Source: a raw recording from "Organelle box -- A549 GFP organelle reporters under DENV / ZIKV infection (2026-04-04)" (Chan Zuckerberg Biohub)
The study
Live A549 human lung adenocarcinoma cells, each well carrying one GFP-tagged organelle marker (seven markers in all), were imaged in 3D every 6 h on a spinning-disk confocal in uninfected, Dengue-virus-infected and Zika-virus-infected wells. For LAMP1 there is one well per condition.

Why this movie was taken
It is one of 8 fields from Zika well A3, within a collection that follows organelles under the three conditions; nobody chose it for what it shows. Left: GFP-tagged LAMP1, a lysosome marker, in grey, as a maximum projection that may not span the cells' whole depth. Right: label-free phase, one plane, reconstructed from brightfield. Scale 0.352 µm per pixel. Five frames, at 0, 6, 12, 18 and 24 h after the first frame; filming began a few hours after virus was added, at an unstated dose. No channel reports which cells are infected. Cells can move, divide or detach unseen between frames. Contrast is fixed (gamma 0.7) and the brightest parts can saturate; bleaching, drift and focus are uncorrected. Fields of one well may overlap and are not independent replicates.

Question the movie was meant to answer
Do the distribution and brightness of LAMP1-GFP, and the shape and number of cells, change over 24 h in a Zika-infected well, and does any change differ from that in uninfected or Dengue wells?

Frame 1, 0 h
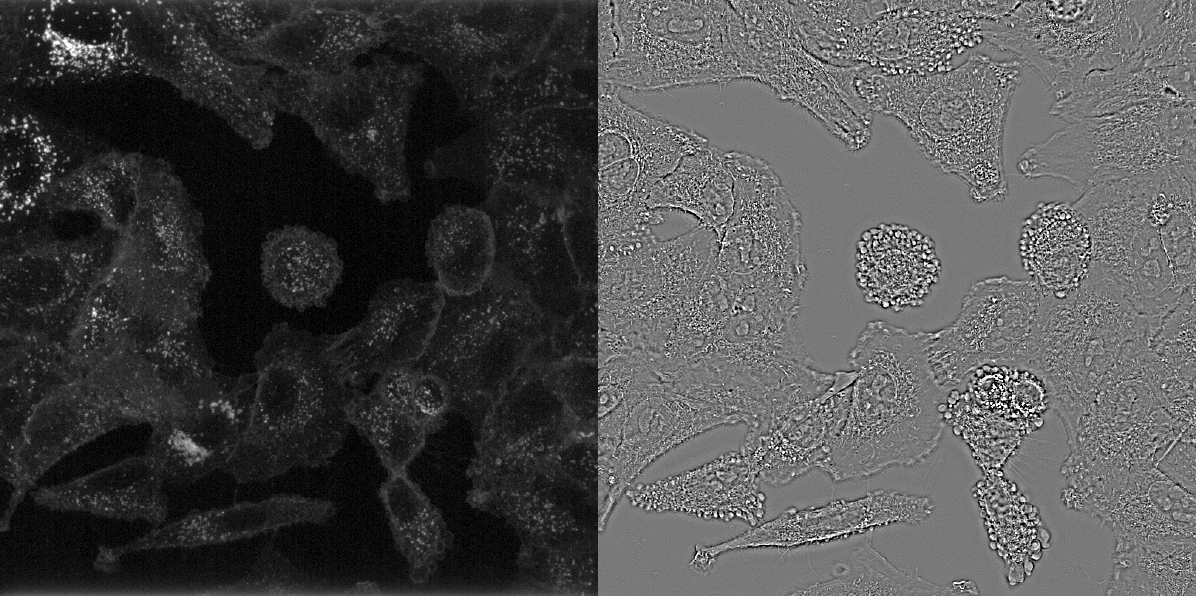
A549 cells break down endocytosed and autophagic cargo in acidic lysosomes, whose limiting membrane carries LAMP1, a heavily glycosylated protein. LAMP1 travels from the Golgi through endosomes, partly by way of the plasma membrane, and motors carry lysosomes along microtubules between the nucleus and the periphery. Zika virus is known to enter through this endosomal route, fuse in response to acid, and then replicate on ER membranes, so the experiment asks whether infection rearranges the lysosomes or costs the cells their shape and attachment.

A few hours after virus was added, most cells are flat and spread, forming a patchy sheet around open ground. Their lysosomes are discrete puncta, often gathered beside the nucleus, while a faint haze and brighter cell borders suggest some LAMP1-GFP lies in the plasma membrane. Two cells carry far brighter, larger-looking puncta ringing a dark nucleus, which probably reflects uneven reporter expression, though swollen or more numerous lysosomes are possible.

A few cells are already rounded or contracted and knobbly with surface blebs, yet the isolated round one still holds distinct puncta. Stress, early death, poor attachment or, for the round ones, division could explain this; so early, and without an infection marker, it cannot be assigned to Zika.

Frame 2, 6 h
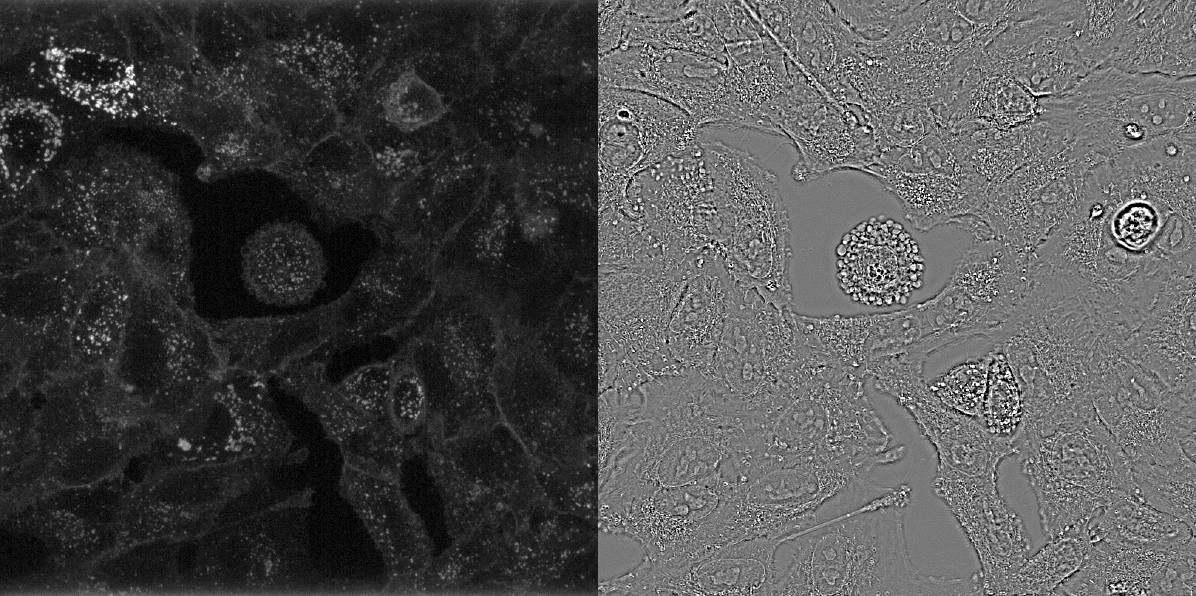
The A549 cells are still spreading and migrating, so over these 6 h the open ground shrinks from about a fifth of the field to under a tenth. Cells from opposite sides now border a smaller gap around the isolated round cell, and flat cells fill much of the area where narrow, spindly ones lay. Actin-driven lamellipodia probably power this; division may add cells, but none is caught here. Where neighbours now meet, faint LAMP1-GFP lines mark their borders, probably surface LAMP1 in adjoining or overlapping membranes.

Blebbing often looks reversible: flat cytoplasm replaces a second blebbed round cell at the edge of the gap, and the elongated blebbed cell of the lower chain has probably spread too, leaving two rounded members pressed together. The isolated cell is still round and blebbed, far longer than mitosis normally lasts, which argues against simple division. Its lysosomes remain distinct puncta, so it has not simply lysed. A new compact, refractile cell on the sheet, hazy in LAMP1-GFP with few puncta, could be dividing, detaching or dying.

Most cells keep scattered or perinuclear lysosomes, and the two very bright cells appear to persist, favouring stable differences in reporter expression. No field-wide lysosome rearrangement or cell loss yet suggests a Zika effect.

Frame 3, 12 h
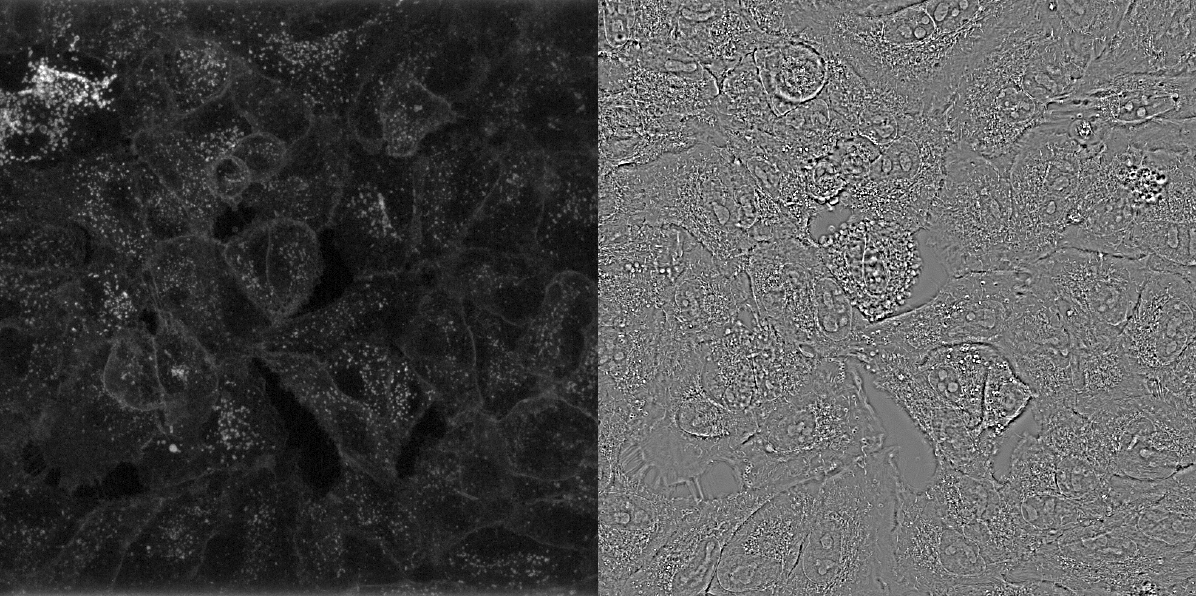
The A549 sheet keeps closing and now seems to be adding cells. Below the gap, a flat area that held one large nucleus at 6 h is occupied by a twin with a thick LAMP1-GFP rim, a straight dividing line and a lysosome cluster in each half, as expected of daughters just after division. Two small round bodies with LAMP1-GFP rims, pressed together beside the gap, could be another division, or one cell inside or on another.

The isolated round cell has joined the sheet: neighbours touch it, it has flattened on one side, and a thin LAMP1-GFP line, probably plasma membrane, splits it into two halves, each with its own lysosomes. It too may be a late-dividing pair, which weakens my earlier argument against division, though a second cell lying against it is possible. The lower blebbed pair stays joined along a similar boundary but is spreading, which fits recovery better than death.

Near where the refractile cell lay there is now a cluster of dark granules, perhaps apoptotic fragments. A small opening crossed by retraction fibres shows cells also pulling apart locally.

The two very bright cells have come together, so their lysosomes form one dense mass; a few look ring-like, from enlarged lysosomes or defocus. Most other cells keep scattered or clustered puncta, so no sheet-wide lysosomal response to Zika is evident.

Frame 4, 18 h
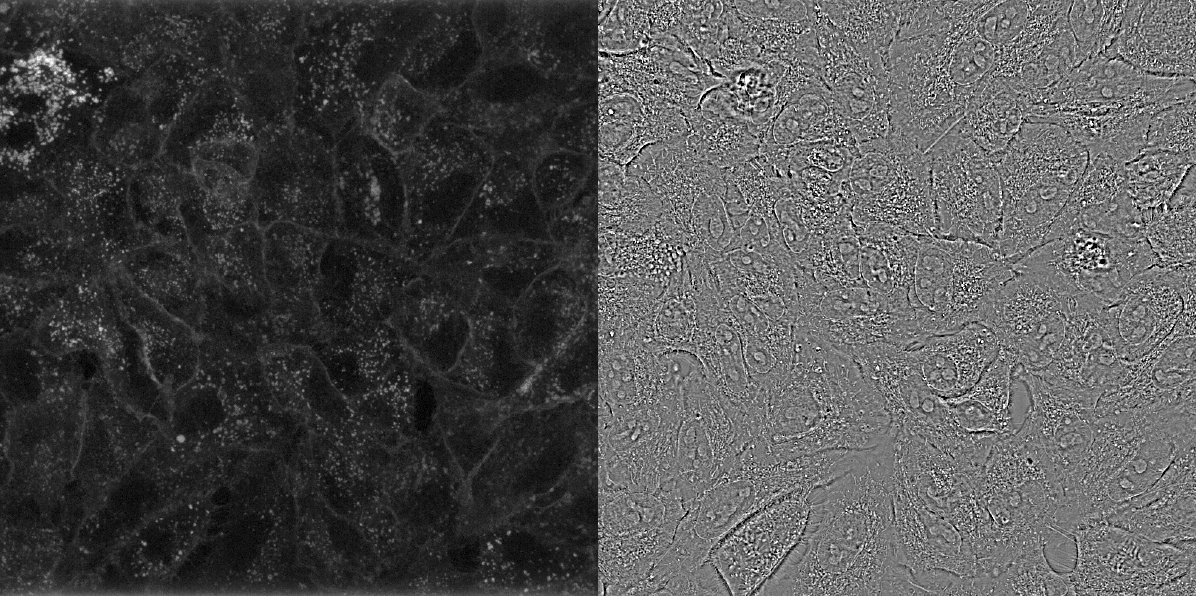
The A549 sheet is now almost confluent: spreading cells have filled the central wedge and the earlier fibre-crossed opening, leaving only small gaps. Pulling apart has not stopped, however; a contracted, straight-edged cell and a small hole elsewhere are now bordered by retraction fibres, so local retraction and closure go on together.

The formerly isolated round pair has probably flattened into the sheet as two neighbours, with a nucleus and lysosomes on each side of a shared LAMP1-GFP border. The other rimmed twin has given way to flat neighbours with smaller nuclei, as two daughters would, and the two small rimmed bodies have spread into lower, still rimmed cells. This supports living, probably recently divided cells, although 6 h gaps prevent certain tracking. The lower blebbed pair is also flatter, with one member still contracted.

Losses look few. A dark granular cluster now lies near where a round cell sat, perhaps that cell's apoptotic remains; the older cluster probably shifted as neighbours moved or engulfed it.

In the brightest cells, lysosomes have spread from a dense band to surround dark, probably nuclear, spaces, suggesting repositioning as the cells change shape. Elsewhere puncta stay small and scattered or perinuclear, so any Zika effect remains undetected rather than excluded.

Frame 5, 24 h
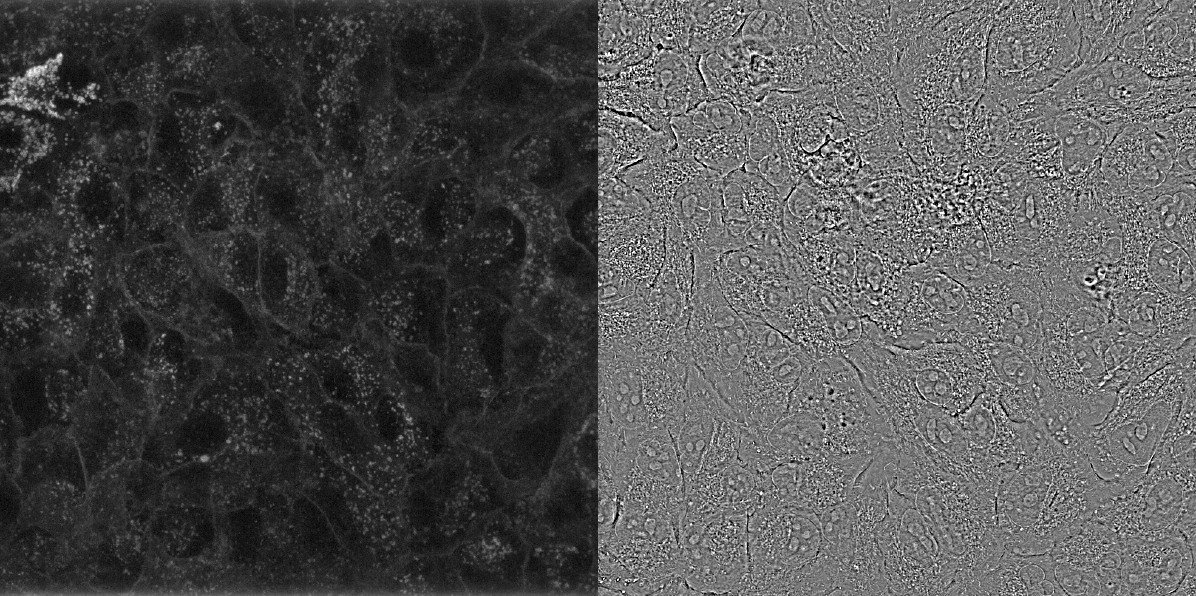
The A549 sheet is now packing rather than spreading: its last small gaps have closed, and about 70 nuclei can be made out by eye where about 33 could at the start. Cells have been added faster than lost, probably mostly by division, although entry from outside is possible and rounded cells hid some early nuclei. The contracted member of the lower pair has flattened among its neighbours, and the formerly isolated pair probably still lies side by side along its LAMP1-GFP border.

The two older granular clusters are smaller or fainter, as expected if apoptotic remains disperse or neighbours engulf them. Dark granules scattered in a cell below the centre might be engulfed debris. Two coarse, granular patches have appeared in the upper middle, one where the small rimmed cells had been. LAMP1-GFP puncta there look ordinary, so debris or cells crowded on top fit as well as dying or vacuolated cells. Zika vacuolates some cell types [PMC9555206], but nothing here ties these patches to infection.

In the brightest cells, lysosomes are packed along a sharper dark gap, probably a cell boundary, and around nuclei. Elsewhere small puncta still skirt dark nuclei. Typical LAMP1-GFP signal over cell area has crept up by about 30% since 0 h while the strongest puncta dimmed slightly, which fits thicker, crowded cells and haze better than lysosomes multiplying. Most cells remain attached and spread.

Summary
A549 cells degrade endocytosed and autophagic cargo in lysosomes, whose limiting membrane carries LAMP1; transport along microtubules positions these organelles. At 0 h, a patchy sheet contained flat cells with scattered or perinuclear LAMP1-GFP puncta, plus several rounded, blebbed cells. Open ground fell from about a fifth of the field to under a tenth by 6 h and about 2% by 12 h, probably by lamellipodial crawling; the sheet was nearly confluent at 18 h and then became more crowded. Some blebbed cells flattened by 6 h, and the isolated round one joined the sheet by 12 h as an apparent pair divided by a LAMP1-GFP line, which had probably flattened by 18 h. Another LAMP1-rimmed twin at 12 h lay where one large nucleus had been, so division probably contributed; visible nuclei about doubled over 24 h. A few cells probably died: granular clusters appeared at 12 and 18 h near earlier round cells and had shrunk or faded by 24 h. Two very bright cells came together and their lysosomes changed arrangement, while most cells kept small, discrete puncta throughout. Border lines became more evident as neighbours met.

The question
The movie answers partly. Cell shape and coverage changed clearly, from rounded and spindly cells in a patchy sheet to a flat, confluent one. Nuclei rose from about 33 to about 70 by eye; migration from outside could contribute. Puncta kept about the same density per cell area, with no field-wide clustering or dispersal. Typical LAMP1-GFP signal over cells rose about 30%, while the strongest puncta dimmed slightly. A second field of the same Zika well behaved similarly (typical signal up about 28%, sheet closed by 18 h). Two uninfected and two Dengue fields changed by only about -13 to +9% and still had 5 to 10% open ground at 24 h. That is not evidence of a Zika effect: the Zika fields started fuller (about 20% open against 31 to 37%), and in the other fields too, cells deep in the sheet were brighter at 24 h than those near gaps, so crowding could explain it. Blebbed cells, very bright cells and granular clusters also occur outside the Zika well. With one well per condition and no infection marker, a virus effect is neither shown nor excluded. The lack of cell loss does not show that infection failed: in other work, wild-type A549 cells kept their confluency through six days of low-dose Zika infection [PMC7349056].

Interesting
1. Blebbed cells recover, and some may then divide. The isolated round cell (0 and 6 h) appears as a pair at 12 h and probably flattens by 18 h; an uninfected field also holds a cell that stays blebbed for 12 h and is flat by 18 h, so Zika is not needed. This could be delayed settling after plating or handling. Confidence is moderate; imaging every 5 to 10 minutes with a nuclear marker would test it.

2. Neighbours may engulf some cells. Small LAMP1-rimmed round bodies lie pressed together at 12 h, and granular clusters shrink later. This could be entosis (live-cell invasion), uptake of apoptotic cells, or death on top of the sheet, but the rimmed bodies spread by 18 h, which fits newly divided cells better, and the refractile cell's rim at 6 h may be only a phase halo. Confidence is low; two-colour co-culture, 3D membrane imaging, caspase reporters and ROCK inhibition could separate these.

3. LAMP1-GFP marks cell borders, in uninfected and Dengue fields as well. New LAMP1 largely reaches lysosomes by way of the plasma membrane in other cells [PMC13193097], so overexpression could leave some at the surface; lysosome exocytosis could add to it, and stacked or upright membranes also brighten in projection. Confidence in the lines is high, in their cause low; surface LAMP1 staining without permeabilisation, including in untagged cells, would test this.

